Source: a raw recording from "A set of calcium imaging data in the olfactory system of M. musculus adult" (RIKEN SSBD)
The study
In vivo two-photon GCaMP imaging of the adult mouse olfactory system, from sensory neurons to mitral/tufted (M/T) cells, comparing activity during nasal airflow (natural breathing, artificial sniffing or continuous flow) and during odors at several dilutions.

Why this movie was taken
It is one of many recordings, not chosen for what it shows, and may be uneventful. It is a limonene trial (1:100, from the file name) in a tracheotomized mouse. GCaMP3 reports calcium in M/T cells (dendrites in glomeruli, inferred); artificial sniffing, one cycle per 0.6 s, is also inferred. Both panels show the same 509 x 509 µm field. Left: gray fluorescence, lightly smoothed. Right: dF/F against the mean of 48-53 s: black no change, red +30%, yellow +80%, white +150% or more, blue -25%, cyan -50%. The 88 frames, 0.429 s apart, cover 39.9-77.3 s of an 81 s recording. Stimulus times are not recorded; onset near 55 s is inferred from sampled trials of this series, and the end is unknown. Limits: 3-frame running mean, no motion or bleaching correction, detector offset not subtracted; sniffs are not resolved, and fast flicker or banding may be aliasing.

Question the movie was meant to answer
Does M/T calcium signal change around the inferred odor time, and if so where, in which direction and for how long?

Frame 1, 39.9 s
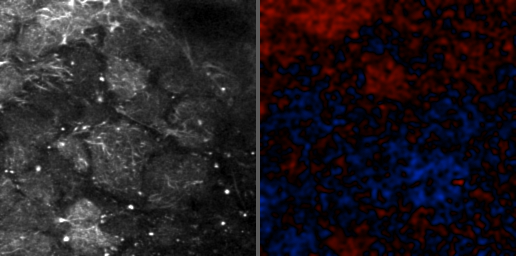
The mouse olfactory bulb is seen here in its glomerular layer, where mitral and tufted cells spread their GCaMP3-filled apical dendrites into rounded tufts about 60-120 µm across. Fine dendritic branches run through the tufts and between them, while dim seams probably hold unlabelled periglomerular cells, glia and vessels. From other work, each glomerulus collects axons from sensory neurons expressing one odorant receptor. Their glutamate depolarizes M/T dendrites, and local interneurons restrain both the terminals and the M/T cells, so an odor can raise calcium in some glomeruli and lower it in others. Because nasal sensory neurons also respond to airflow pressure, artificial sniffing in this tracheotomized animal can itself drive M/T cells. Limonene will test how odor changes that ongoing drive.

The bulb is now probably in its pre-odor state, with modest, uneven activity. Calcium is slightly above the later reference in the densely labelled glomeruli at one edge of the field and in a well-labelled glomerulus nearby, but slightly below it in a large, dim glomerulus beside the biggest tuft. The glomerulus-sized patches suggest fluctuating airflow-driven or spontaneous activity, but one frame cannot exclude sniff aliasing, which could produce the broad bands, or slow drift. None of this is evidence of an odor response.

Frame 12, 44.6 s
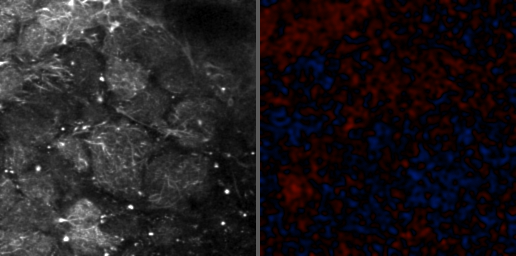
The bulb stays in a fluctuating, probably pre-odor state, with no sustained calcium change. M/T dendrites in the densely labelled edge glomeruli brighten weakly near 39.9, 41.6, 42.9 and 44.6 s and fade between. The biggest tuft and the well-labelled glomerulus below it rise briefly near 40.8 s, when the edge group is weaker, and are mostly back near reference by 42.5 s.

The edge group's spacing of roughly 1.5 s is what a 0.6 s sniff would alias to at this frame rate, so these cells are plausibly following airflow, with the apparent slow rhythm created by sampling. Glomeruli peaking at different moments could reflect different sniff phases or scan timing; brain motion is another possibility. This makes slow drift alone a poor explanation for the earlier patches.

The large dim glomerulus beside the biggest tuft is below reference in most of these frames, though less strongly than at first, hinting at a slower shift in its baseline. A weak rise in a dim glomerulus near the lower edge group at 44.6 s is too small to call a response.

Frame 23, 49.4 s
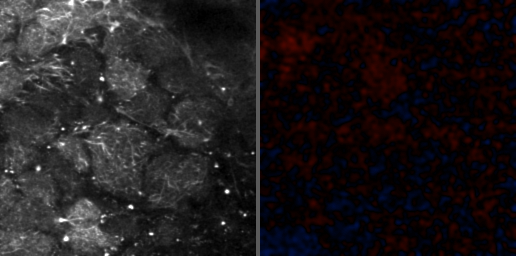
The bulb still shows ongoing activity before the inferred odor time, with no lasting change. The dim glomerulus noted at 44.6 s brightens further at 45.5 s, fades by 46.3 s and has lost its distinct patch by 46.8 s. My earlier caution about its size was too strong: this looks like a brief, local calcium rise in M/T dendrites. It probably reflects spontaneous or airflow-driven input, since it precedes the inferred odor onset.

The edge group again rises weakly around 46.3, 47.6 and 49.4 s, consistent with the aliased sniff rhythm. The large dim glomerulus beside the biggest tuft dips most clearly at 47.6 s, within its own outline, and is near reference again by 48.5 s. Its dips tend to coincide with the edge group's rises, which weakens the idea of a slow baseline shift. The M/T cells there may follow a different sniff phase or be inhibited during airflow, but scan timing could also produce the opposition. From 48 s the frames contribute to the reference itself, so the smaller deviations need not mean quieter cells.

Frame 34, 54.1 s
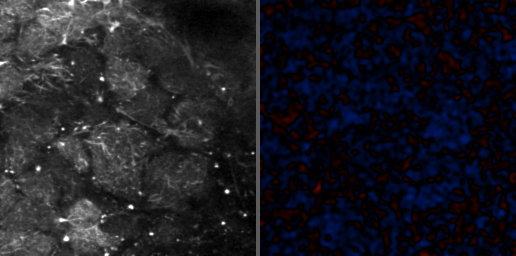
The bulb goes on fluctuating weakly, with no sustained glomerular response by 54.1 s, just before the inferred odor onset. The clearest changes are in the rounded glomerulus lying above the large tuft next to the biggest one. Its M/T dendrites dip at 50.2 s, rise briefly at 52.4 s and are below reference again at 54.1 s. Because the change reverses, it probably reflects spontaneous or sniff-phase-dependent drive rather than lasting inhibition. The biggest tuft dips separately around 51.9 s.

The edge group falls from its 49.4 s rise and then shows only small rises, near 50.6, 51.9 and 53.7 s. They are weaker than before but keep the spacing of roughly 1.5 s, so these cells probably still follow the aliased sniff rhythm, most of which the running mean hides.

By 53.2-54.1 s much of the field lies slightly below reference, without following glomerular outlines. Less airflow-driven activity could contribute, but bleaching or a small focus shift is at least as likely, so this is not evidence of odor-evoked suppression.

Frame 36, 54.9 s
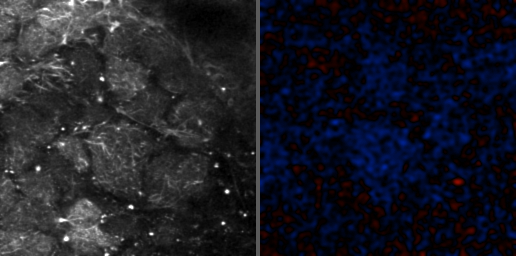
The bulb reaches the inferred odor time without any glomerulus showing a clear response; instead, weak decreases shift between neighbouring glomeruli. M/T dendrites in the rounded glomerulus above the large tuft stay about 5% below reference at both 54.5 and 54.9 s. The well-labelled glomerulus above the biggest tuft dips by a similar amount, and the biggest tuft itself falls by 54.9 s. The well-labelled glomerulus below it goes the other way, rising weakly at 54.5 s from below reference and fading again by 54.9 s. The edge group dips at 54.5 s and is back at reference one frame later, as its sniff-like rhythm would do.

These dips partly follow glomerular outlines, so the bleaching or focus shift I favoured at 54.1 s cannot be the whole explanation. Fluctuating airflow drive or local inhibition probably contributes, though scan timing remains possible. The biggest tuft dipped similarly near 51.9 s, so its present fall is not yet evidence of odor-evoked suppression; it would have to persist or deepen.

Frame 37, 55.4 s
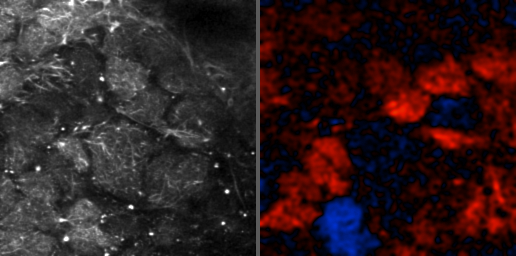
The bulb now shows the pattern expected of an odor response, appearing within one frame interval near the inferred limonene onset. M/T dendrites gain calcium by about 20-25% in the glomerulus just above the biggest tuft, in a dim one farther up and outward, in the group flanking the tuft and running down from it, and in flattened dendrites between the rounded glomerulus and the large tuft. The well-labelled glomerulus below the biggest tuft instead loses about 15% of its signal across its whole outline. The running mean blurs the exact onset and makes these first values too small.

Limonene probably recruits some receptor inputs, while local interneurons silence the falling glomerulus or its sensory input weakens. Such a fall requires ongoing calcium activity beforehand, plausibly airflow-driven. Opposite changes in adjoining glomeruli, with anatomy in place, make bleaching or a focus shift unlikely.

The biggest tuft and its large neighbour stay near reference, so the 54.9 s dip was not the start of suppression. The rounded glomerulus above that neighbour is only weakly low, within its earlier range. Persistence is still untested.

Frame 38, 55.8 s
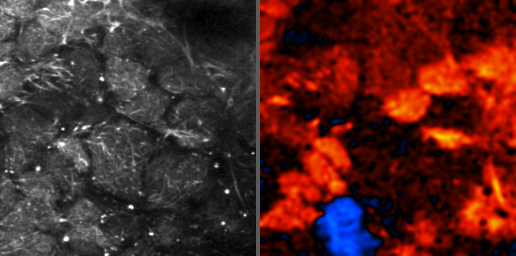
The limonene-like response is strengthening and recruiting more of the bulb. M/T dendrites just above the biggest tuft, farther up and outward, and beside the tuft roughly double their gain, to about +40-45%. The flattened dendrites between the rounded glomerulus and the large tuft approach +60%. Dim tissue on the outer side rises too, including one thin process that stands out along its length and is probably a single M/T dendrite. Some of this ramp is the running mean filling in a faster onset.

The suppressed glomerulus deepens to about -24%, nearly in step with the excited ones, so its drive was probably removed as fast as theirs was added. Inhibition by interneurons would fit. So would loss of input: in other work, suppressed M/T responses often coincided with glutamate falling below baseline [PMC8059884].

The biggest tuft and its large neighbour stay near reference, and the rounded glomerulus returns there, so its weak dip was not lasting suppression. Weak gains elsewhere may be broader recruitment or out-of-focus light.

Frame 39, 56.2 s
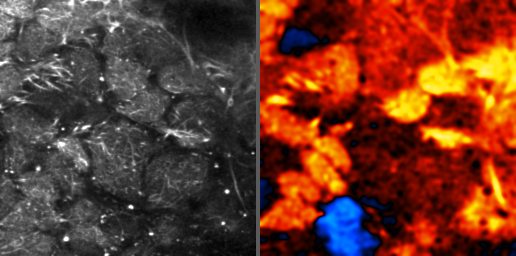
The limonene-like response is spreading to more glomeruli while the first responders keep climbing at different paces. M/T dendrites in the glomerulus above the biggest tuft and in the dim one farther out reach about +80%, and the flattened dendrites about +90%, whereas the group flanking the tuft gains less. A dim glomerulus beside the coarse, bundled dendrites, raised by about 23% at 55.8 s, now reaches roughly +50% across its outline. The bundles reach about +70%, and a glomerulus in the far corner of the edge group jumps to more than +60%. These cells are probably recruited later or more slowly. The running mean alone would not produce such unequal ramps, but sniff phase could.

A second, weaker decrease, still below 10%, now fills a rounded glomerulus of the edge group next to that newly active one. Local interneurons driven by active neighbours could cause it, as could loss of airflow-driven input. The first suppressed glomerulus reaches about -30%.

The biggest tuft, its large neighbour and the rounded glomerulus gain only about 10-15%, which may include out-of-focus light, so the response remains selective.

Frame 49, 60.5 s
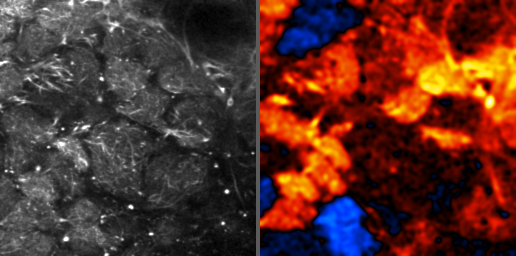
The limonene-like response has peaked and is relaxing unevenly while inhibition widens. The outer tissue beside the large tuft fades first, from 56.2 s, and its thin process soon after. Most other responders crest near 57.1 s, when even the two largest tufts reach about +17%; those return almost to reference by 60.5 s. By then M/T dendrites above the biggest tuft are down to about +50%, yet the dim glomerulus farther out stays near +75%, and the lowest member of the flanking group is stronger than at 56.2 s. A small rounded structure on a process, probably a cell body, passes +150% by 57.1 s and stays high.

The second suppressed glomerulus deepens to about -15% and its decrease spreads into adjoining tissue of the edge group. A third decrease is present by 56.7 s in tissue at the field's edge, beyond the lowest flanking glomerulus, and persists near -13%. The first eases only slightly, from -30% to about -25%.

Such divergent time courses fit receptor adaptation plus slower interneuron inhibition better than bleaching or passive GCaMP3 decay after odor removal, though fading sensory drive could contribute.

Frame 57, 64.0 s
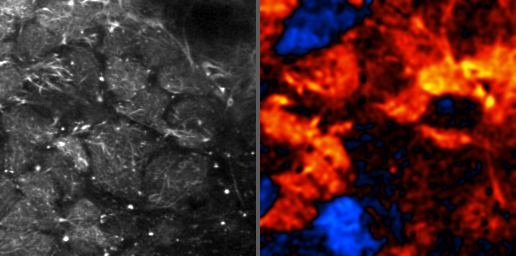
The limonene-like response is now in slow decline, with excitation weakening while suppression holds. M/T dendrites above the biggest tuft and in the flanking group slip to roughly +35-45%. The lowest flanking member, a late riser, now fades fastest, losing about half its gain, from near +60% to below +30%. The dim glomerulus farther out remains among the strongest, near +58%. The probable cell body stays above +150% until about 60 s, then dims. The excited glomeruli brighten slightly together near 61.4 and 63.1 s, about the spacing that a 0.6 s sniff would alias to, so these cells probably still follow each sniff during the odor.

The decline takes seconds, longer than GCaMP3 calcium signals usually need to decay after a brief burst, so some drive probably continues. Mitral cells are known to adapt to continuous odor [PMC5719977]; tapering odor could also weaken it. The first suppressed glomerulus shows no clear recovery and the second deepens slightly, suggesting that inhibition or reduced sensory input persists.

The rounded glomerulus loses its own weak gain and ends a few percent below reference in its upper part by 63.5-64.0 s. That lies within its pre-odor range, so it is not evidence of delayed inhibition.

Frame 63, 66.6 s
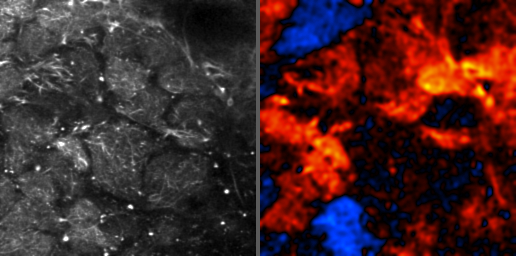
The limonene-like response keeps declining slowly and unevenly, with no abrupt switch-off. M/T dendrites in the dim glomerulus beside the coarse bundles slip from about +30% to +20%. Parts of the bundles also weaken, and by 66.6 s tissue between them is near reference. The lowest flanking glomerulus fades a little more, to about +18%. The dim glomerulus above the biggest tuft and farther out falls from about +64% to +51% but is still the strongest. The flanking glomerulus nearest the biggest tuft declines least, holding near +46%, and the flattened dendrites hold near +33%. Such unequal persistence fits receptor-specific adaptation or differing affinity for a tapering odor, but these frames cannot separate the two.

The first two suppressed glomeruli are still low more than ten seconds after onset, so inhibition or reduced airflow-driven input probably continues and the odor may still be present. They drift in opposite directions, the first easing to about -22% and the second deepening to about -19%, which suggests separate causes.

The rounded glomerulus and the biggest tuft stay within a few percent of reference, no more than they fluctuated before the odor, so neither shows delayed inhibition.

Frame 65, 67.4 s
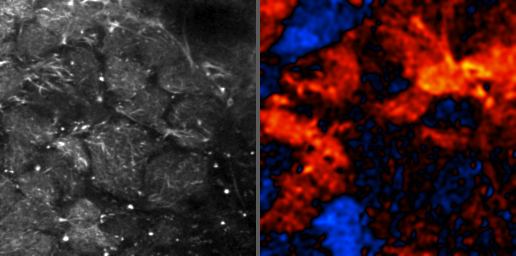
The limonene-like response weakens faster over these 0.9 s, in several glomeruli together. M/T dendrites in the flattened group fall from about +34% to +19%, the flanking glomerulus nearest the biggest tuft from +46% to +32%, and the thin outer process from +20% to +6%. The well-labelled glomerulus above the biggest tuft slips from weakly raised to reference. The large tuft next to the biggest one falls a few percent below reference.

A shared fall of this kind could be the first sign of waning sensory drive, already blurred by the running mean. The glomeruli have dipped together with the sniff rhythm before, so a low sniff phase remains possible until the next frames. The dim glomerulus beside the coarse bundles holds near +22%, so the fall is not uniform.

The first suppressed glomerulus starts to ease, from about -22% to -18%, while the second stays near -20%. The dim glomerulus farther out remains strongest among the glomeruli, though it too has slipped, to roughly +43%.

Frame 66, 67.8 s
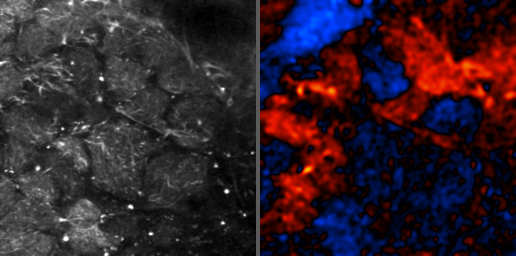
The bulb shifts toward less calcium in most responding glomeruli at once, while a few structures start to rise. M/T dendrites in the well-labelled glomerulus above the biggest tuft drop to roughly -11% across its outline and the rounded glomerulus to about -10%. The dim glomerulus farther out slips to about +30%, the flanking glomerulus nearest the tuft to +19%, and the dim one beside the coarse bundles to near +13%. Two short segments of the bundles go the other way, from about +35% to +50%. The lowest flanking glomerulus, which had been fading, climbs from +18% to +24%, and a thin process bordering the biggest tuft begins to stand out. Some cells are therefore gaining drive or losing inhibition as others lose it.

The second suppressed glomerulus deepens to about -25%, and the adjoining tissue of the edge group falls with it from -11% to -24%. The first eases to about -8%, its clearest loosening yet.

Opposite changes in the glomeruli above and below the biggest tuft also occurred at 54.5 s, but were much smaller. Odor removal therefore fits better than a low sniff phase, though persistence is needed to confirm it.

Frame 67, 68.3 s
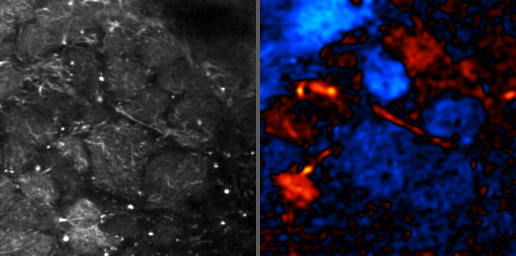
Limonene drive now appears to be ending: excitation collapses across most responders at once, far faster than the earlier decline. M/T dendrites in the dim glomerulus farther out fall to about +6%, and those just above the biggest tuft, in the flanking group and beside the coarse bundles reach reference. The corner glomerulus of the edge group drops from about +10% to -12%.

A few structures do the opposite and gain calcium as the others lose it. The lowest flanking glomerulus climbs again, to about +31%, the process leaving it to +62%, and two segments of the bundles to about +60%; the thin process bordering the biggest tuft also strengthens. Retained calcium cannot rise, so these cells are probably excited or released from inhibition at odor offset.

Suppression splits. The first suppressed glomerulus returns close to reference, as expected if an odor-locked inhibition or input loss were lifted. The second deepens only to about -28%; the adjoining, more densely labelled edge tissue falls further, to about -39%, and the well-labelled glomerulus above the biggest tuft to about -26%. The rounded glomerulus and both large tufts also fall. Lingering interneuron inhibition or adapted, weakened airflow drive could explain this.

Odor offset probably began near 67.5 s, though its time is unrecorded and an airflow change could look similar.

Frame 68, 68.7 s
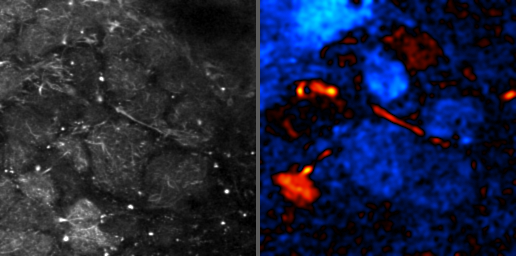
The bulb is finishing its offset: most excitation is gone, an offset response peaks in a few structures, and post-odor suppression is at its deepest in the edge group. M/T dendrites in the dim glomerulus farther out and in the flanking glomerulus nearest the biggest tuft reach reference or just below, and those just above the tuft fall to about -7%.

The lowest flanking glomerulus rises to about +34%, roughly twice its level at 67.4 s. The two bundle segments reach about +65-70%, and the thin process bordering the biggest tuft brightens along its length. In other work a subset of M/T cells responds to falling odor concentration [PMC6397952], and some juxtaglomerular neurons respond at odor offset [PMC3578271]. Rebound from inhibition or sudden release by tiring interneurons could produce this here.

The tissue adjoining the second suppressed glomerulus reaches about -43%, while that glomerulus holds near -28% and the one above the biggest tuft near -26%. The biggest tuft deepens to about -15%. The corner edge glomerulus, strongly excited during the odor, is now about 22% below reference. Lingering interneuron inhibition or adapted airflow drive fits these glomerular decreases. The first suppressed glomerulus stays close to reference, supporting true release there.

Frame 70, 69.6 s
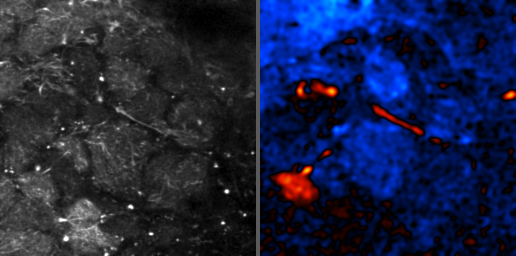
The bulb is now relaxing from its offset, with the offset response beginning to decay and post-odor suppression starting to lift in the edge group. The tissue that fell furthest there recovers from about -41% to -32%, the second suppressed glomerulus eases to -24%, and the one above the biggest tuft to -21%. Fading interneuron inhibition or returning airflow-driven input could explain this. The first suppressed glomerulus is at reference, consistent with restored drive.

The biggest tuft does not recover, staying near -15%, and the rounded glomerulus stays near -12%. M/T dendrites that had been excited just above the biggest tuft, beside the bundles and in the middle of the flanking group slide to about -10%. They may be undershooting through spike adaptation or lingering inhibition, although drift could add to so small a change.

The lowest flanking glomerulus falls from about +31% to +27% and the bundle segments from about +60% to +50%, while the thin process bordering the biggest tuft is at its brightest and levelling. They rose as neighbouring tissue dimmed, and the small stable bright spots kept their size, so a focus shift is an unlikely cause; late firing followed by calcium decay fits better.

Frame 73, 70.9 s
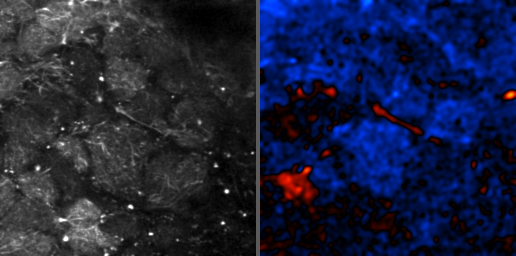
The bulb keeps returning toward its pre-odor state, but its glomeruli recover at different speeds. M/T dendrites in the well-labelled glomerulus above the biggest tuft lose most of their decrease by 70.4 s, until its outline merges with the faintly low surroundings, and the second suppressed glomerulus and its neighbouring edge tissue ease to about -11 to -13%. Local inhibition is probably fading, or airflow-driven input is returning. The biggest tuft and the rounded glomerulus stay near -15% across their outlines, and the corner edge glomerulus near -24%, so their recovery lags, although drift could contribute a few percent.

The offset response now fades too. The two bundle segments drop fastest, from about +40% to +20%, the process leaving the lowest flanking glomerulus from +43% to +31%, and that glomerulus to +18%; the thin process bordering the biggest tuft dims in parallel. Calcium clearance after a brief bout of late firing fits this shared decay. A small isolated structure at the outer edge of the field, beyond the probable cell body, does not join in and holds above +50%.

From 70.4 s dim tissue between the bundles and the biggest tuft turns patchily, weakly positive. That could be resumed airflow-driven activity, but it is within the earlier fluctuation range.

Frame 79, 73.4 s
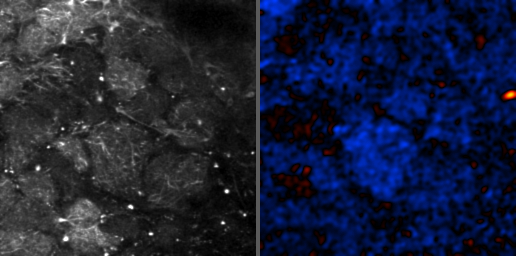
The offset response is draining away, while the biggest tuft stays locally suppressed. M/T dendrites in the lowest flanking glomerulus lose their gain steadily, from about +18% to near +3% by 73.4 s, roughly six seconds after the inferred offset. The process leaving it and the thin process bordering the biggest tuft decline in parallel and break up; the bundle segments go earlier. This shared fade favours calcium clearance or waning late firing. The small isolated structure at the outer edge instead stays at about +55-60%, so its cell is probably still active or clears calcium slowly.

The biggest tuft's weak decrease, roughly -15%, stands out across its own outline at 71.7-73.0 s, then softens slightly. Its similarly labelled large neighbour is only a few percent low, so uniform drift or bleaching explains it poorly; persistent interneuron inhibition or weaker airflow-driven input is more likely. The rounded glomerulus has been low since the offset and now eases from about -16% to -9%, so this is a slow recovery rather than a new fluctuation. The formerly excited glomeruli just above the biggest tuft and beside the bundles stay near -12%, below the unlabelled tissue around them, which supports a true undershoot.

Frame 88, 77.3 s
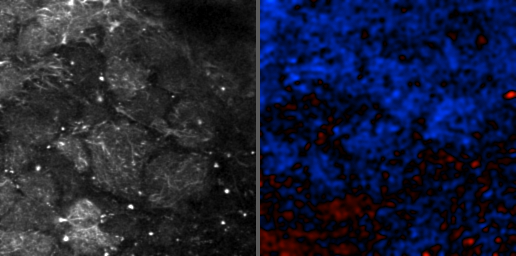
The bulb is settling back into weak, fluctuating activity as the biggest tuft's late suppression lifts. M/T dendrites there keep a distinct decrease until 74.7 s, lose it unevenly from 75.2 s, and merge with the weakly low surroundings by 77.3 s, near -7%. Fading interneuron inhibition or returning airflow-driven input fits this local recovery better than bleaching, which would not reverse.

The lowest flanking glomerulus rises again to about +7% at 76.0 s and is back at reference by 77.3 s; it flickered by as much before the odor, so resumed airflow or spontaneous drive can explain it. The small isolated structure at the outer edge holds near +60% until 74.7 s and then falls to about +27%, suggesting firing or slow calcium clearance long after the odor. The probable cell body that was brightest during the odor lies elsewhere and is already below reference.

At 77.3 s the first suppressed glomerulus and lower-edge glomeruli rise weakly while the rounded one dips. These late changes resemble pre-odor fluctuations, and their partly banded pattern leaves sniff aliasing possible, so they are not evidence of rebound. The glomeruli just above the biggest tuft and beside the bundles remain near -12%; part of that could be drift, but seams nearby have fallen less.

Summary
Each glomerulus pools sensory axons that, from other work, express one odorant receptor; they excite M/T dendrites, while interneurons restrain both. Before the inferred odor time, 39.9-54.9 s, the M/T cells showed only weak, reversing fluctuations, several with the 1.5 s rhythm to which a 0.6 s sniff would alias. By 55.4 s several glomeruli gained calcium while the well-labelled one below the biggest tuft lost about 15% of its signal, reaching -30% by 56.2 s. Excitation recruited further glomeruli, mostly peaked near 57 s at about +70-110%, then declined slowly, probably through adaptation or tapering odor. A second suppressed glomerulus, in the densely labelled edge group, appeared by 56.2 s and deepened. Near 67.5-68.3 s most excitation collapsed, suggesting odor offset. The first suppressed glomerulus then returned to reference, while edge tissue adjoining the second reached -43% and the glomerulus above the biggest tuft about -26%. At the same moment the lowest flanking glomerulus, two bundle segments and a thin process rose in an offset response that decayed by about 73 s. Most decreases eased from 69.6 s. By 77.3 s the bulb was near its starting state, with decreases of about 10-20% left in several formerly excited glomeruli.

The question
Yes: M/T calcium changes around the inferred odor time, in both directions. Frames at 54.9-56.2 s show onset, with increases above, beside and beyond the biggest tuft and a decrease below it; the two largest tufts gain at most about 17% and only briefly. Most excitation lasts about 13 s, to 68.3 s. The first suppression lasts about as long; others continue past 68.7 s, and a separate offset excitation runs from about 67.8 to 73 s. A second limonene trial of the same field repeats the onset map, the suppressed glomeruli and the offset response, so these are not chance events or a stray focus shift. Without stimulus times or an odor-free trial, attribution to limonene and offset near 67.5 s remain inferences; the running mean blurs onset.

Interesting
1. Suppression has at least three time courses: prompt and released at offset, delayed and outlasting it, or appearing only near offset. This could reflect separate inhibitory circuits or loss of sensory input, which accompanies M/T suppression in other work [PMC8059884]. The differences are clear and repeat; the mechanism is uncertain. Imaging sensory terminals, or blocking GABA receptors locally, would separate them.

2. Limonene may remove ongoing airflow-driven activity. The first suppressed glomerulus carries the sniff-like rhythm before the odor, and that rhythm shrinks by more than half while it is suppressed, in both trials. Confidence is moderate, since the rhythm is aliased and smoothed. Stopping airflow without odor, imaged faster than the sniff cycle, would test it.

3. The lowest flanking glomerulus fades to +18% during the odor and then doubles to +34% at 68.7 s, as bundle segments rise from about +36% to +65-70%. M/T cells responding to falling odor concentration are known [PMC6397952]; rebound from inhibition is another possible cause. Varying odor duration, with electrical recording, would test whether the rise follows offset.

